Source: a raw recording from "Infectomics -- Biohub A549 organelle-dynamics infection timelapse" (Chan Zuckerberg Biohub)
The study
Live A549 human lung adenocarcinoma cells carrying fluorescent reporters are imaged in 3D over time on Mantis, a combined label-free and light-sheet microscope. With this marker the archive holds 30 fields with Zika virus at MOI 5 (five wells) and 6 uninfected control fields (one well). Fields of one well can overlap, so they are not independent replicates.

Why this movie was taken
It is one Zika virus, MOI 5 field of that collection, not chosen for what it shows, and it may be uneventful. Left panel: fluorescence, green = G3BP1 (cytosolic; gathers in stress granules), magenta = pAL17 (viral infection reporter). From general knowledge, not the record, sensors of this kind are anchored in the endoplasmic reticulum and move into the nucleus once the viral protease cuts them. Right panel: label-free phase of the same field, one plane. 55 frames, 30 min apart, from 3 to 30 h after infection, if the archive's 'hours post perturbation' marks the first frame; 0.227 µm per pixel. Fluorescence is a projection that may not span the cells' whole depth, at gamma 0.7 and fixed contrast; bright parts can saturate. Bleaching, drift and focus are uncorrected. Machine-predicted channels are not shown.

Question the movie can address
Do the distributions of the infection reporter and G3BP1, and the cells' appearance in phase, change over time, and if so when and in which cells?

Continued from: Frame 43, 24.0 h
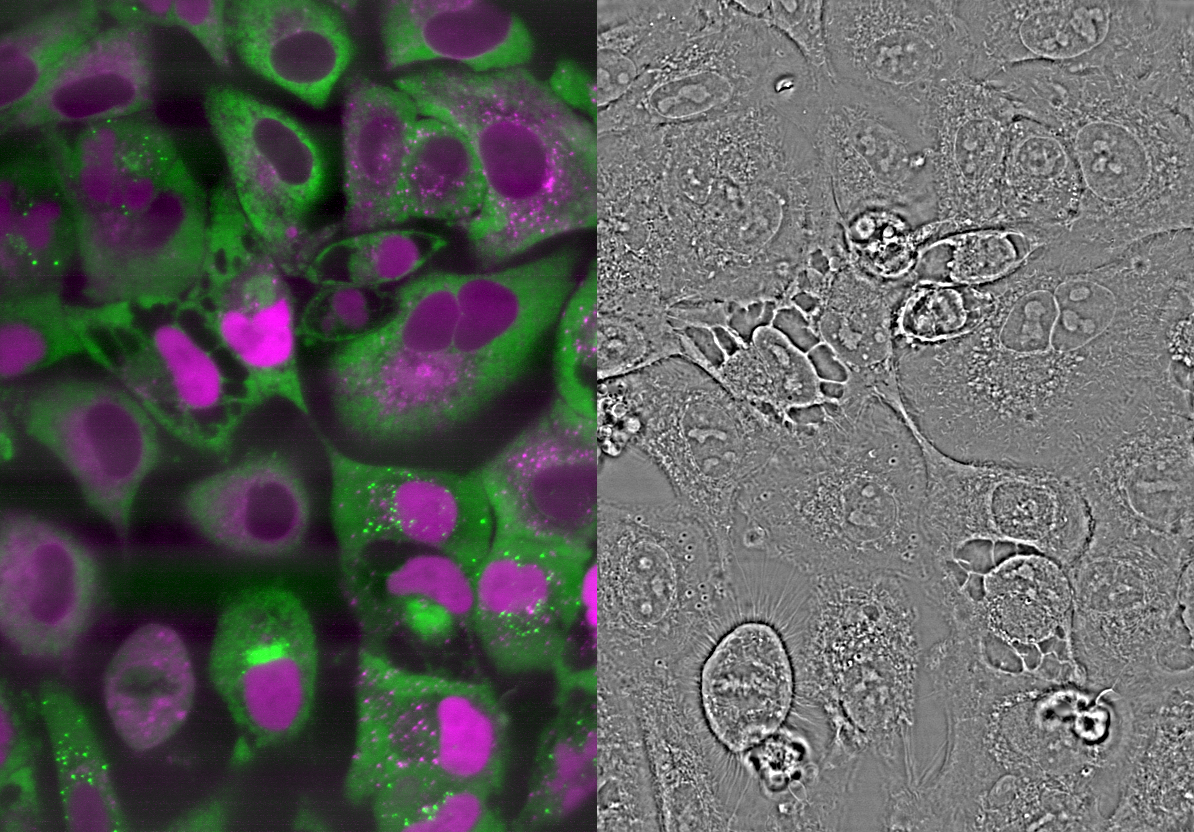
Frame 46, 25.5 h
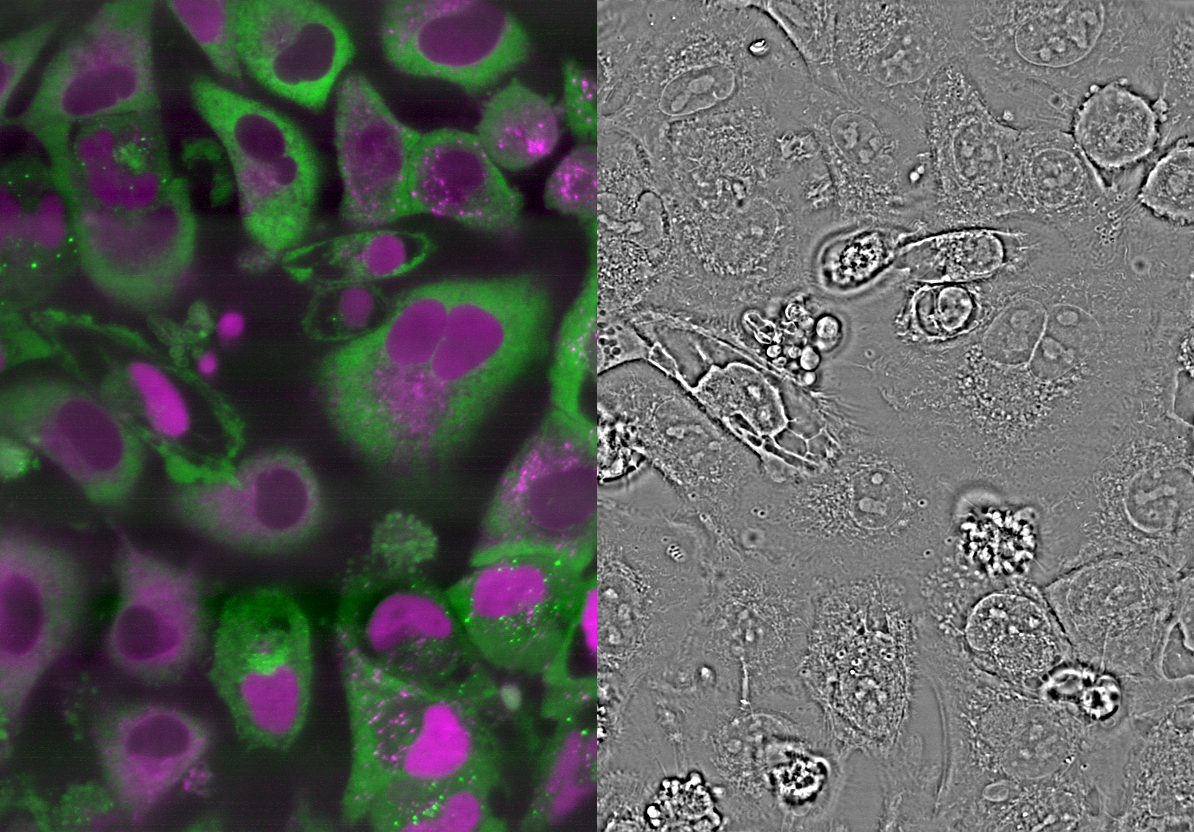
Protease-active cells are now dying in a cluster, and not all of them swell first. The puncta-bearing cell with a bright pAL17 nucleus in the right-centre is spread and unvacuolated at 24 h, yet by 24.5 h it is a mass of blebs and then a compact remnant without a nuclear signal. My slow-swelling-then-breakdown sequence is therefore not the only route. At the lower-left edge, another cell with G3BP1 puncta appears to collapse into blebs by 25.5 h.

The upper cell of the strongest pAL17 pair retracts at 25 h and by 25.5 h is blebs with round pAL17 fragments, suggesting apoptotic nuclear fragmentation. It dies before its partner, which vacuolated earlier and still keeps an intact nucleus, so vacuole age does not set the time of death. In the lower-right vacuolated cell, the large clefts shrink and the G3BP1 body fades.

Low-pAL17 cells keep dividing: the lower-left mitosis yields daughters joined by a thin thread, probably a midbody bridge, and the upper-right cell rounds at 25 h and becomes two by 25.5 h.

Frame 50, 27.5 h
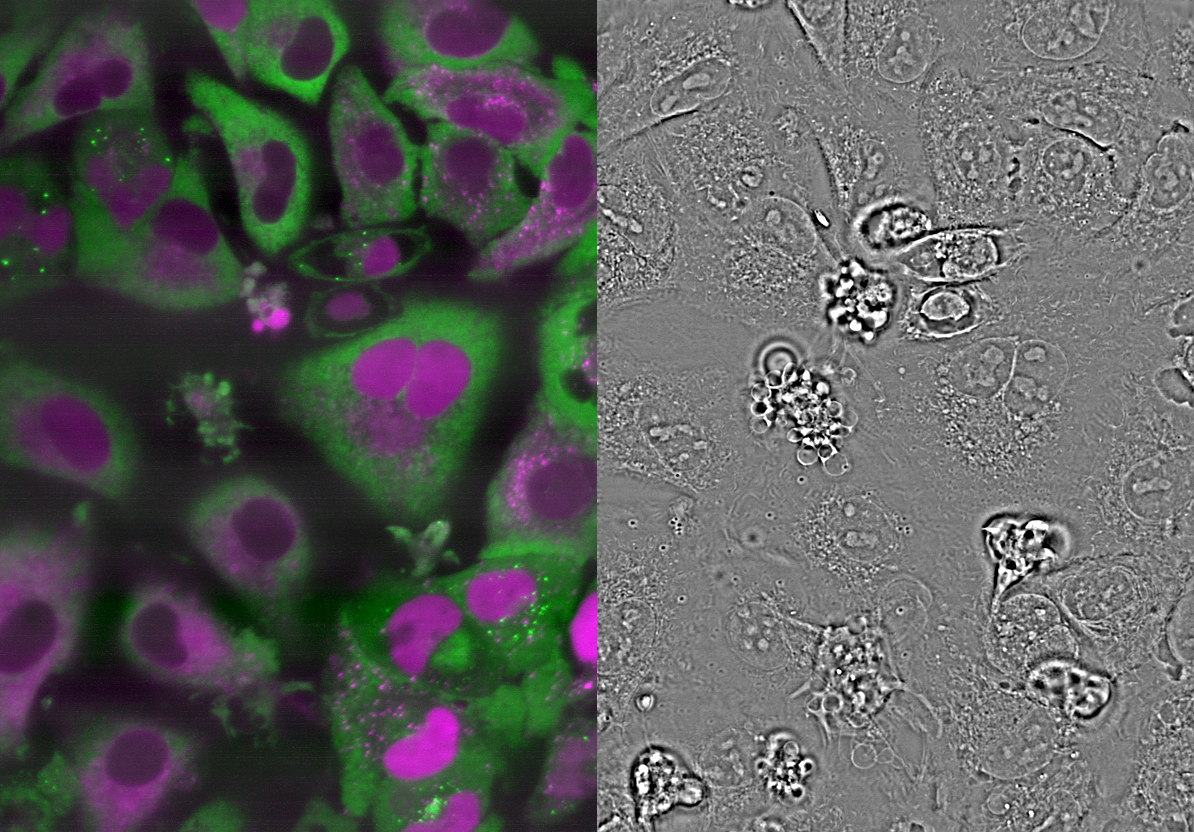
Two more protease-active cells die abruptly, while a third loses its large vacuoles and survives. The lower cell with the dense G3BP1 body, which had developed a few clear vacuoles, shows that body loosening at 25.5 h; by 26 h its bright pAL17 nucleus is gone and it is a rough, spiky remnant. The lower cell of the strongest pAL17 pair keeps its nucleus and swollen compartments through 26 h. By 26.5 h blebs and G3BP1-lined rings occupy its place, probably rupture or shrinkage with nuclear breakdown. Remnants shift too much to assign each pAL17 fragment to one partner.

Vacuolation is not always a path to death. In the lower-right cell whose clefts were shrinking, the large compartments are no longer seen by 26–26.5 h, G3BP1 again fills the space around an intact, pAL17-bright nucleus, and only a diffuse G3BP1-rich zone remains where its body was. Resorbed vacuoles fit best, though spreading neighbours may cover part of the space. The two thin-rimmed sisters still hold nuclear pAL17, and the upper one shows small G3BP1 puncta along its rim from 26.5 h. The large cell with paired nuclei, the one whose division regressed, stays unvacuolated as both nuclei gain pAL17 together, by about a third in this interval.

In an upper-left cell, the juxtanuclear G3BP1 cluster disperses into separate puncta by 27 h, again favouring reversible assembly. The upper-right mitotic daughters respread by 26 h with reporter-rich perinuclear puncta, so cell cycling and death continue side by side.

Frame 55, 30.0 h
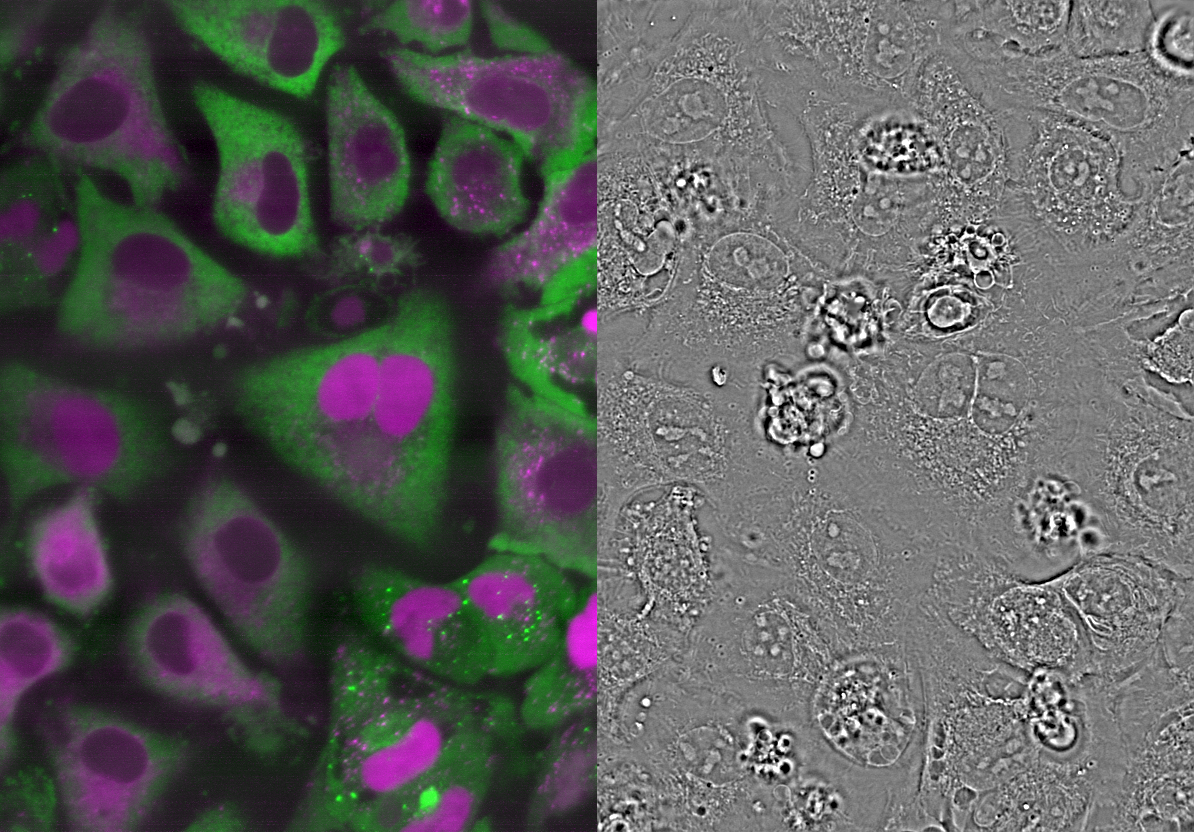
Protease-active cells keep dying in staggered fashion. The upper thin-rimmed cell holds its swollen form and nucleus through 28.5 h, then by 29 h collapses into blebs around a small bright nucleus whose pAL17 fades by 30 h, probably by leakage or degradation. Its sister below survives, still vacuolated. The upper-left cell whose G3BP1 cluster had dispersed contracts at 28.5 h without obvious large vacuoles, blebs at 29 h and has lost its fluorescence by 29.5 h. Its reversible assembly therefore did not mean recovery.

In the lower-right pAL17-bright group, G3BP1 puncta enlarge and one body compacts by 30 h, while their nuclei stay bright. The cell there that lost its vacuoles is still intact, now with separate G3BP1 puncta in place of its juxtanuclear body. The large paired-nuclei cell keeps bright nuclei, diffuse G3BP1 and no vacuoles, so protease activity need not trigger visible condensation or early injury, though dose and timing are unknown.

A low-pAL17 left-edge cell rounds at 29 h, is two-lobed at 29.5 h and yields two daughters by 30 h. Cleavage-like relocation, G3BP1 condensation and death remain confined to a subset of cells. Bright nuclei are rare in uninfected fields of the same collection, which supports a viral cause for the relocation; the cause of each death stays probable.

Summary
Zika polyprotein is made at the ER and partly cut by the viral NS2B-NS3 protease. If pAL17 works like similar sensors, that cut releases it into the nucleus. G3BP1 condenses with stalled mRNA when translation is arrested.

From 3 to 8 h the cells crawled, changed contacts and divided, with pAL17 mostly perinuclear and G3BP1 diffuse. Nuclear pAL17 first rose convincingly in several cells at 8.5–10.5 h, and more followed, one as late as 23–27 h. G3BP1 puncta appeared in one cell at 10.5 h and in likely protease-active cells by 12.5–13 h, then coalesced, clustered, dispersed or re-formed. From 16 h several protease-active cells filled with vacuole-like compartments, and many later collapsed abruptly into blebs. Others died without marked swelling, one vacuolated cell still survived at 30 h, and another lost its large vacuoles and stayed intact. Cells with low nuclear pAL17 divided to the end, but early division gave no protection: sisters born at 9.5 h both vacuolated, and one of those born at 12 h later blebbed. Infection probably progressed unevenly, or some cells escaped it or lacked a detectable response.

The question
The movie answers the descriptive question clearly: both reporters and the phase appearance changed, in a subset of cells. The 3 and 7 h frames show mostly dim nuclei and diffuse G3BP1. By 14.5 h some nuclei are pAL17-bright and G3BP1 is punctate in several cells. At 22.5 h vacuolated and blebbing cells lie beside healthy-looking ones, and by 30 h remnants are scattered among intact cells.

It answers the causal question in part. Sampled every 3 h, nuclei more than twice as bright as adjacent cytoplasm made up about one in five measured nuclei here (18 of 97) and about one in four in each of two other infected wells, but about one in fifty (6 of 276) in three uninfected fields, which grew dense with only isolated dying cells. That supports a viral cause for the relocation. The controls come from one well, and an automated spot count did not separate G3BP1 puncta from ordinary texture across fields. Mitotic mixing briefly mimics cleavage, puncta and nuclear signal do not always coincide, and there is no viral stain.

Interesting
1. Slow vacuolation often preceded sudden breakdown, but its duration did not predict death, and in one cell the large vacuoles that formed by 23.5 h were gone by 26–26.5 h with the nucleus intact. It could be ER swelling or paraptosis-like injury that some cells reverse. I am confident of the sequence, fairly confident of the reversal because neighbours overlap, and not of the mechanism. An ER-lumen marker, membrane-integrity dye and caspase inhibitor would test it.

2. G3BP1 took several forms: brief puncta, juxtanuclear clusters, a body that nearly vanished at 20.5 h and re-formed by 22 h, and a denser body kept for about 13 h until its cell died by 26 h. In other work only about 10% of Zika-infected Huh7 cells held stress granules at 24 h (PMC6613768), so granules in a minority of cells would not be surprising. The differences are clear, their identity uncertain. Co-labelling TIA1, eIF3 and viral RNA, with cycloheximide or PKR loss, would separate them.

3. The large paired-nuclei cell arose when a division at 7.5–8 h regressed by 9.5 h. Its nuclei stayed dim until about 22.5 h, then brightened together more than twofold by 27.5 h, with diffuse G3BP1 and no vacuoles. One shared cytoplasm would supply cleaved reporter to both, and late infection or higher tolerance could explain the absence of injury. I am fairly sure of the shared cytoplasm, not of why it responded late. A membrane marker, photobleaching, longer imaging and a cleavage-resistant reporter would test this.

